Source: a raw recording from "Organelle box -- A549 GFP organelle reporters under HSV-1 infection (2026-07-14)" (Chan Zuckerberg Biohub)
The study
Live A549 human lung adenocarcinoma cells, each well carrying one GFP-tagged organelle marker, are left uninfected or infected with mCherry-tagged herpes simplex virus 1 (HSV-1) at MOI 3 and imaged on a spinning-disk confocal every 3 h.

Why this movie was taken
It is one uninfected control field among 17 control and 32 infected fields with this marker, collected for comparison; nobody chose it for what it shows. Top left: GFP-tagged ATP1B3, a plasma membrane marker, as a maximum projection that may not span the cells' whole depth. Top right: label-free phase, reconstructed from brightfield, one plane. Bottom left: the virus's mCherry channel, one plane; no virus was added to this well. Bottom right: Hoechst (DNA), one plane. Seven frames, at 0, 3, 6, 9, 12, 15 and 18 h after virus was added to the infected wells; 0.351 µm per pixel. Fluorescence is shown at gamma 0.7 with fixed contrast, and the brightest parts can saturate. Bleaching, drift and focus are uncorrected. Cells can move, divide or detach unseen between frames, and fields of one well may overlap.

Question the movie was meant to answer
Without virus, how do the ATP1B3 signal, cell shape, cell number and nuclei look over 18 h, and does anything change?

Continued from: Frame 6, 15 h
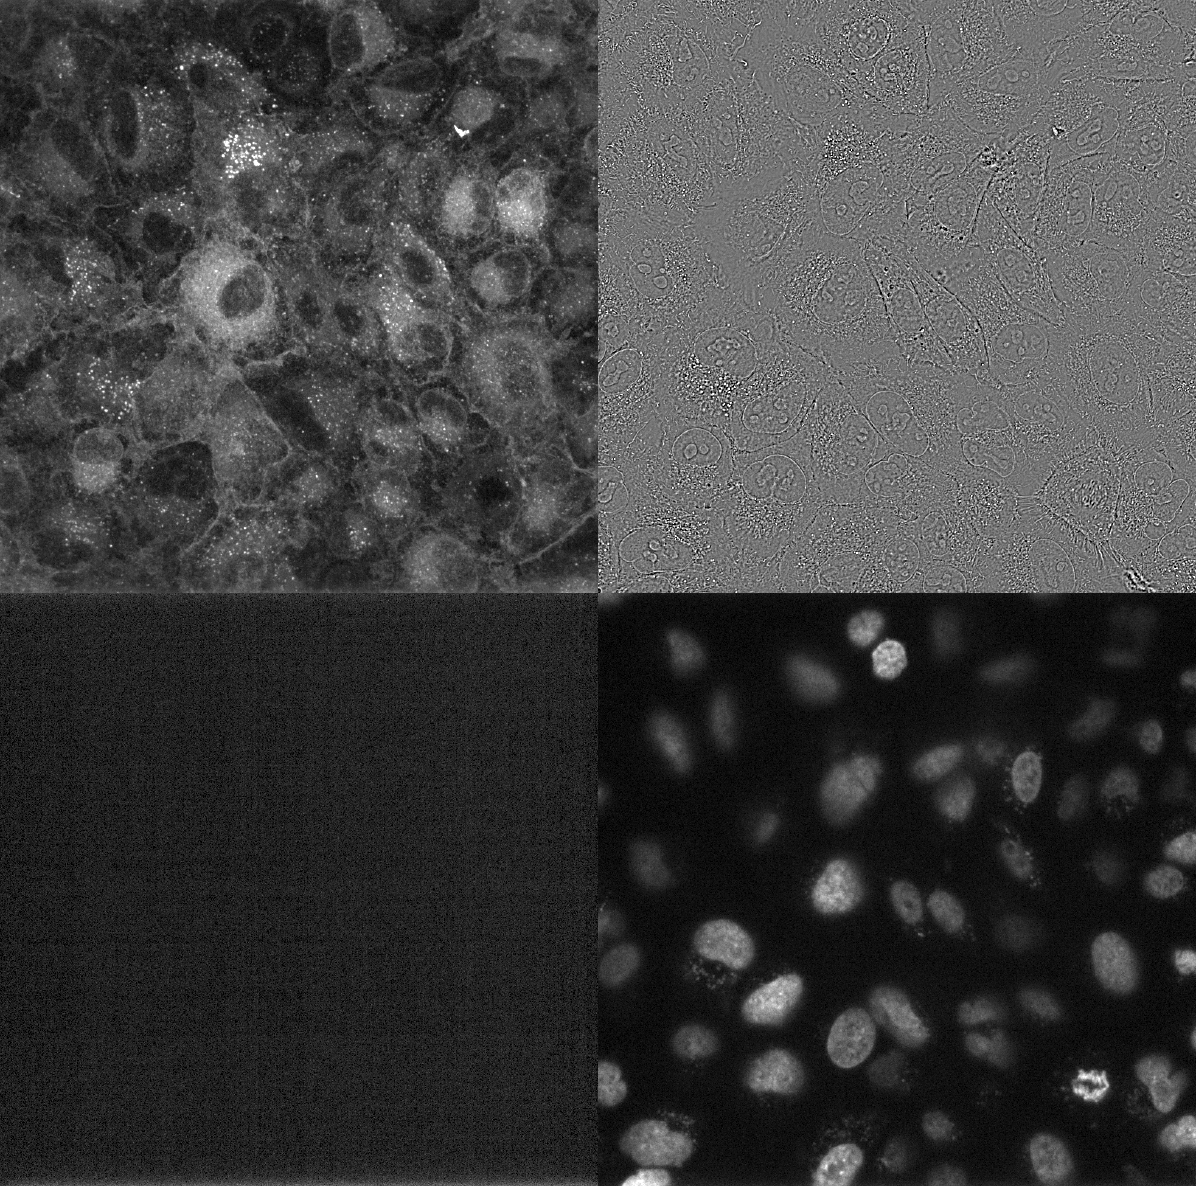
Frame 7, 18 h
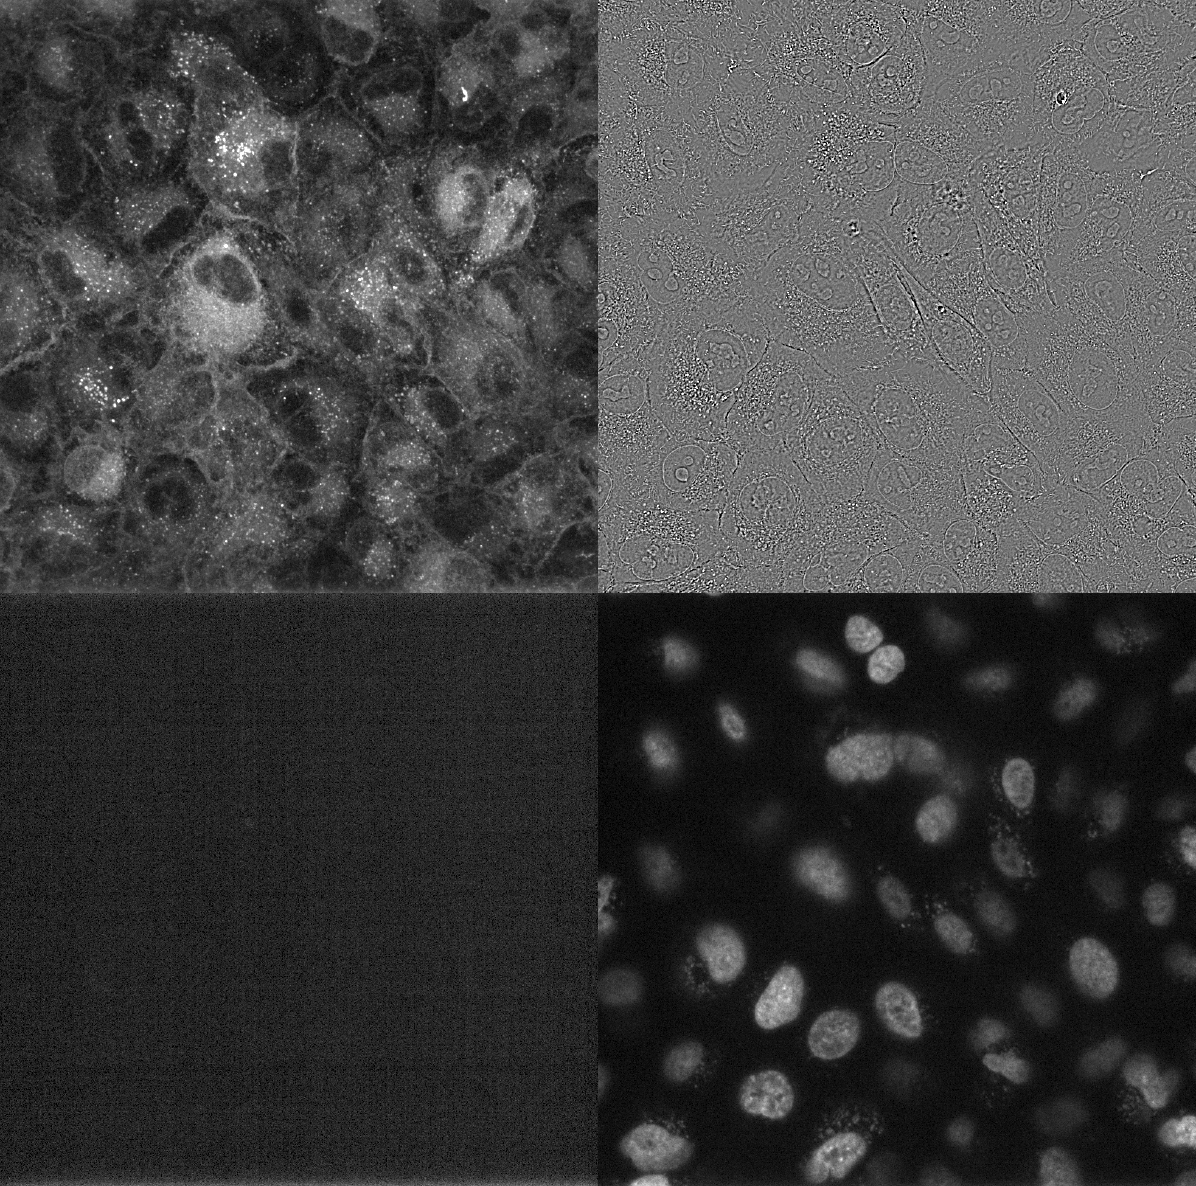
The sheet completes another probable division: the prometaphase chromosome ring at lower right is gone, its spiky cell margin has relaxed, and two new, similarly dim interphase nuclei flank its former position about 25 µm apart, probably its daughters. Near the top, the two sister nuclei remain adjacent but are smoother and more evenly matched, fitting chromatin decondensation into G1. I see no clear mitotic figure now; a coarse nucleus is cut off at the left edge.

The spindle-shaped cells' nuclei have moved apart, from about 14 to 24 µm, as two separate cells would. The puncta-rich upper cell carries a large, lobed nucleus and a slightly brighter ATP1B3 surface, perhaps through marker accumulation or shape change. The bright central and upper-right cells persist.

A barely visible mCherry speck matches a phase-dense body, suggesting autofluorescent debris. Over 18 h, then, uninfected cells spread, divide and occasionally die, with nuclear abnormalities and cell-specific ATP1B3 brightening. Rounding was confined to mitotic, dying or not-yet-respread cells. The marker never left the contacts and surfaces, but bright puncta and contact contrast dropped across the field in the first 6 h and have only partly returned.

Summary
ATP1B3 is a subunit of the Na⁺/K⁺-ATPase, which in other work sustains the ion gradients that set cell volume. Here it marks membranes in an A549 sheet that filled its gaps and kept growing. At 0 h, crisp ATP1B3 borders joined the cells around open gaps covering about 10% of the field, one free edge was ruffling and one cell was in mitosis. By 3 h, cells had flattened into the gaps and the ruffle had moved; by 6 h, under 1% was bare. One probable apoptotic body appeared at 3 h, lost most of its Hoechst signal by 6 h, persisted as a shrunken remnant at 9 h and was gone by 12 h. Division continued: there were mitotic figures at 9, 12 and 15 h, an unseen probable division at upper right between 9 and 12 h, and two adjacent nuclei at 15 h, probably sisters, were smoother at 18 h, fitting G1. Between 0 and 6 h, borders grew less crisp and bright puncta thinned across the field; afterwards a few cells brightened, including a central one from 9 h and two at upper right from 12–15 h. The mCherry channel stayed essentially empty.

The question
Partly answered. Without virus, cells change from a gapped layer (0 h) to an almost continuous, crowded sheet (6–18 h), with no lasting or widespread rounding. Visible nuclei rise from roughly 36 to 56, though focus, migration and unseen loss prevent attributing this to division alone. Most nuclei stay intact and oval, and several are smaller or dimmer later, perhaps from division, crowding or focus. ATP1B3 keeps its surface, contact and punctate pools, but not unchanged: bright puncta fall from about 2 to 0.6 per 100 µm² of cell area by 6 h and recover to about 1 by 18 h, and contact contrast falls by about a third and then stays near that level. Three other uninfected fields, two of them in another well, show the same early fall in puncta and contact contrast, so this is a shared baseline change rather than a virus effect. Handling, cell flattening, bleaching, focus or projection depth could cause it. A few fields from two wells cannot separate these or set normal rates.

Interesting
First, ATP1B3 puncta cluster beside the nucleus in one upper cell from 9 h, among phase-dense granules, and its body is brighter by 15–18 h. A comparable cluster was already present in another cell at 0 h, so this is probably a variable cell state rather than a late response. Pump subunits may be in endosomes, lysosomes or lamellar bodies, which A549 cells form in long-term culture or when ABCA3 is overexpressed [PMC7846596]. The clustering is clear, the compartment unknown; EEA1, LAMP1 and ABCA3 staining plus surface labelling would test it.

Second, Hoechst specks gather beside several interphase nuclei from 0 h on, and more are resolved from 6 h, when nuclei are also in sharper focus. They share the perinuclear zone of the ATP1B3 puncta but do not coincide with them clearly above chance, and strongly protonated Hoechst fluoresces weakly [PMC7674423], so dye trapped in acidic vesicles is only one low-confidence option. Mitochondrial DNA, micronuclei or contaminating DNA are alternatives. LysoTracker, TFAM and lamin staining, a mycoplasma test and a Hoechst dose series would separate them.

Third, the compact, blebby body with two nuclei at 0 h has a membrane between its nuclei throughout, loses its blebs by 9 h, and becomes two spindle-shaped cells whose nuclei are 24 µm apart at 18 h. Slow respreading of joined daughters is the best reading, with moderate confidence because the division itself was not seen. Faster imaging with membrane, tubulin and midbody markers, at varied light doses, would test delayed abscission and any phototoxic contribution.

